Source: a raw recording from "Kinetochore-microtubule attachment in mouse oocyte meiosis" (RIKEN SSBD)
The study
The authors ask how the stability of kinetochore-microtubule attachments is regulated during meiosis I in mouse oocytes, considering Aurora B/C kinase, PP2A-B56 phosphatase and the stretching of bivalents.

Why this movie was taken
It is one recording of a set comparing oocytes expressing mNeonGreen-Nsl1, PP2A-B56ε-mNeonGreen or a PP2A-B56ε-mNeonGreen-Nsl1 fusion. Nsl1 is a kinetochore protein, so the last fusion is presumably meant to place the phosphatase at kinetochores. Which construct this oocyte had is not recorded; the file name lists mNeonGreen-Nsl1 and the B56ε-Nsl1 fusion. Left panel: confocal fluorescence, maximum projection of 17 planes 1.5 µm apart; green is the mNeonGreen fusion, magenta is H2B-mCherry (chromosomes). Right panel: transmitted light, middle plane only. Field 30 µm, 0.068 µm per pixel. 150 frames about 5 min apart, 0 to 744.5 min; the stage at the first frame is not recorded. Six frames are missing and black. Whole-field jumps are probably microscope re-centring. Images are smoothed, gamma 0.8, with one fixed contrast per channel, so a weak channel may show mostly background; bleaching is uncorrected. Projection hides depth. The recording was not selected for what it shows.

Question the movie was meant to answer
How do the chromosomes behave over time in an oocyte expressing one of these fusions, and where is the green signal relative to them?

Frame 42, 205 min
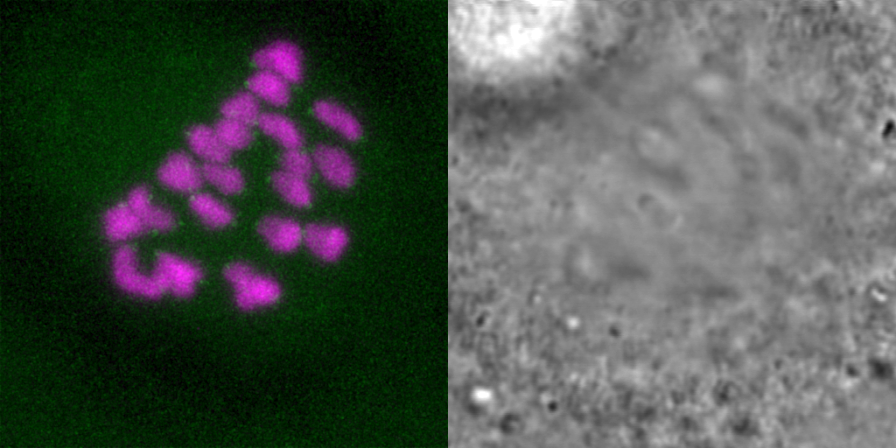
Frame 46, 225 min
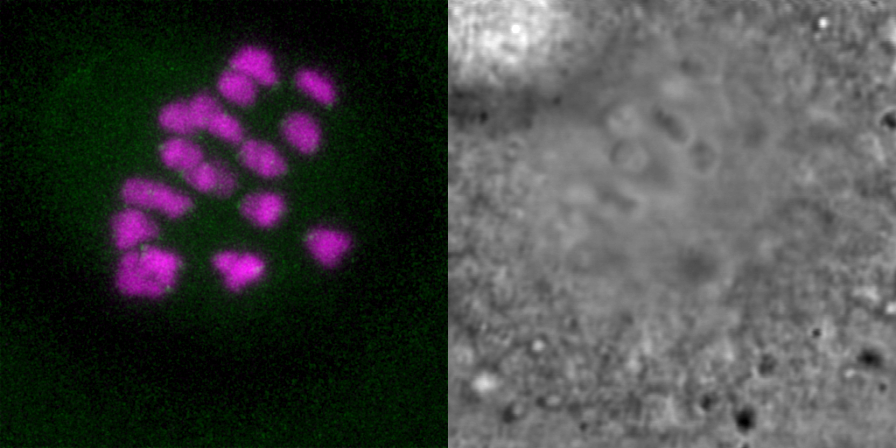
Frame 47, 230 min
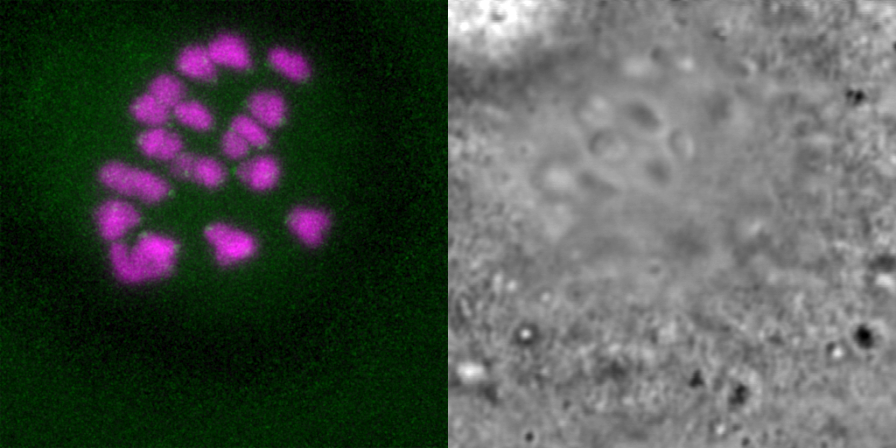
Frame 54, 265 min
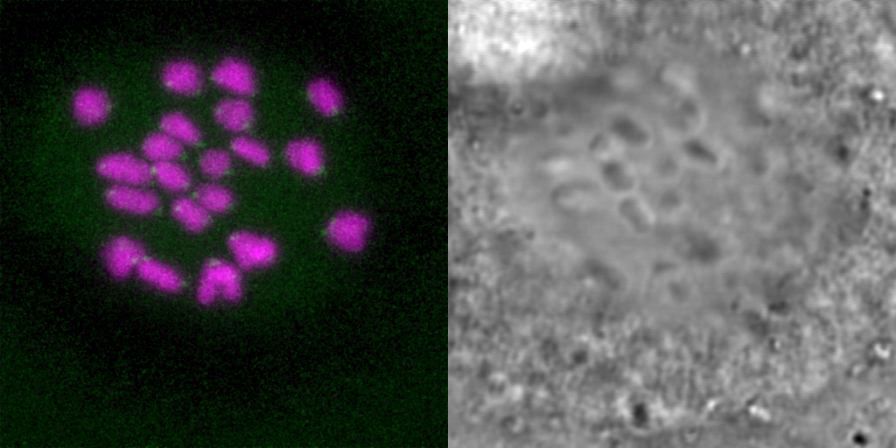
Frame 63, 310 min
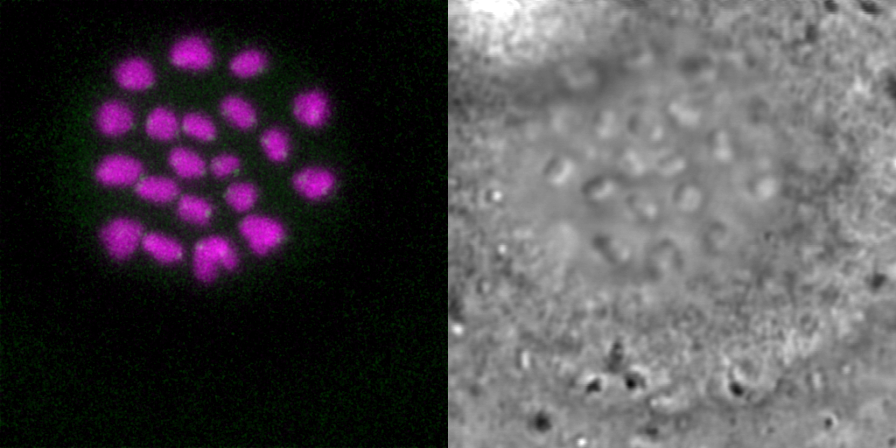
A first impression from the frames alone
Bivalents bi-orient while dispersing along the spindle, after losing an earlier row. Seen: a nearly straight row at 200 to 205 min breaks up, and the array then spreads along the shared bivalent axis from about 16 to 22 µm by 265 min, while most bivalents already carry a fusion punctum at each end along that axis. They gather only by 310 min. Known: in other mouse oocytes bivalents are reported to collect in an equatorial belt before stable bi-orientation. Inference: end-on attachments may form away from the equator and central alignment be lost for an hour, possibly because fusion-bearing kinetochores attach early or unevenly. Tilt contributes, but tilt of the later, smaller disc alone would not yield a 22 µm array.

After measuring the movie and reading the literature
Egg chromosomes line up, scatter, then regroup
In three of four recordings of dividing mouse egg cells, paired chromosomes that had drawn into a band appeared to spread along the direction they were pointing for roughly half an hour to an hour and a half and then regrouped, but only in one recording can a turning of the whole group be largely ruled out as the cause.

Three tests the claim needs cannot be made here: three-dimensional positions relative to poles, attachment stability, and oocytes of known construct.

After nuclear breakdown the bivalents formed a hollow ring, then by 205 min a band whose near-straight edge is the 'row'. The array then widened along the direction in which bivalents pointed, from 16 to 22 µm at 265 min, and shrank to 15-17 µm by 310-330 min. The observation is sound, although the 22 µm rests on a few outlying bivalents and the standard deviation rises only from 3.7 to 4.6 µm.

The movie is a maximum projection, and projection could have produced much of this. By 310-400 min nearly all bivalents lie in the single transmitted-light plane, in a round disc, and anaphase separates two round sets. A 20 µm belt turning towards the viewer would also widen, and equal spreads along and across at 265 min are what a face-on disc gives. Against turning as the sole cause, an affine map of twelve rim bivalents from 225 to 265 min leaves 2.6 µm of error, against 2.9 for no tilt (partly hand-read), and the array is longer along its axis than across. I hold true dispersal in this oocyte as about even.

The siblings help unevenly. A projected spread and regathering occurs in two of three (three of four oocytes in all). Only in other2 is tilt largely excluded: bivalents up to 6.6 µm long lie in the image plane, and the array goes from 14.9 to 24.1 to 12.8 µm along them while staying 23 µm across up to the peak. This assumes that long bivalents lie along the spindle axis. Some end-lying bivalents carry both puncta on one side. In other3 the array goes from 17.7 to 24.7 to 14.8 µm but narrows across from 22 to 17, so turning remains possible. other4 speaks against generality: only a small rebound, 11 to 14 µm, before a tight plate.

So the spread is seen; stable attachment off the equator, and any effect of the fusion, are untested. The reader's interpretation is partly supported.

The nearest paper I opened, PMC12457643, gives belt, then spindle elongation and bivalent stretching, then plate, with inner chromosomes stretching first. Only the transient axial spread is left over, and Kitajima 2011, Takenouchi 2024 and the source paper, none of which I could read, may already contain it. A three-dimensional comparison with known constructs would decide.

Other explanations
(1) Tilt: an edge-on belt of about 20 µm turns towards the viewer, about 0.45 as the main cause in the main movie. For: hollow ring earlier, face-on disc later with all bivalents in one focal plane; equal SDs at 265 min; larger bivalents outside (rho 0.43-0.57 in four of five frames; 0.23 in the fifth); projected length falls 3.35 to 2.9 µm while the array widens (not reproduced by); the affine fit from frame 46 to 54 stretches 1.31-fold along 161 deg, as tilt would. Against: that fit leaves 2.56 µm rms against 2.91 rigid (R2 0.89), over 12 partly hand-read rim bivalents, so a rigid flat plate fits poorly, though a thick or changing belt is not excluded; extent is larger along the axis than across it (22.0 against 17.5), which a flat round disc cannot give, but this rests on a few bivalents; other2 disperses with bivalents in-plane. (2) Whole-spindle swelling: similarity scale 1.01 from frame 46 to 54 argues against; about 0.03. (3) Segmentation artefact: visible gaps and repeats argue against; about 0.02. (4) Early attachment stabilisation by the fusion: the three spreading oocytes and the one that does not could differ in construct, but it is unrecorded; untestable here.

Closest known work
Nearest opened: PMC12457643 (passages; Kif11 haploinsufficiency, 2025). Same: chromosomes congress to the rim of the future equator (prometaphase belt, citing Kitajima 2011), elongation stretches bivalents, they align at the equator, and those moving to the inner region stretch earlier (citing Takenouchi 2024). Differs: the passages read do not describe a transient axial spread after the belt; that spread is what is left as possibly new. PMC12214816 (opened, passages; MPS1, 2025): timing of bipolarization and attachment stabilisation; no such spread in the passages read. PMC7072534 (opened, passages): review of timed PP2A-B56 recruitment. PMC6063951 (opened, passages): bivalents rotate after first bi-orientation in mouse meiosis I; no array-wide dispersal in the passages read. PMC2615114 (abstract only): Drosophila achiasmate homologs move dynamically on the prometaphase I spindle, some initially in opposite half-spindles; a different organism and unpaired homologs. Kitajima 2011 and Takenouchi 2024 were not available; Kitajima 2011 tracked all kinetochores and may already plot this.

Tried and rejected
Transmitted-light contrast as a depth measure: clear by eye, weak in numbers. Automatic kinetochore-pair spans: threshold failed in dark frames (hundreds of false spots); a stricter version found few pairs and failed to detect the obvious long bivalents of other2 and other4, so it is not evidence either way. Automatic tracks before frame 56 had identity swaps; hand-read rim positions were used instead. Factorisation of tracks for frames 56-77: two components hold 99.1% of variance, so no large rotation then, but it cannot address 205-265 min. In other3 isolated bivalents were not long at the peak (90th percentile 3.7 µm, 12 objects), so it does not match other2 in that respect. Missing frames were skipped; bleaching does not affect positions.

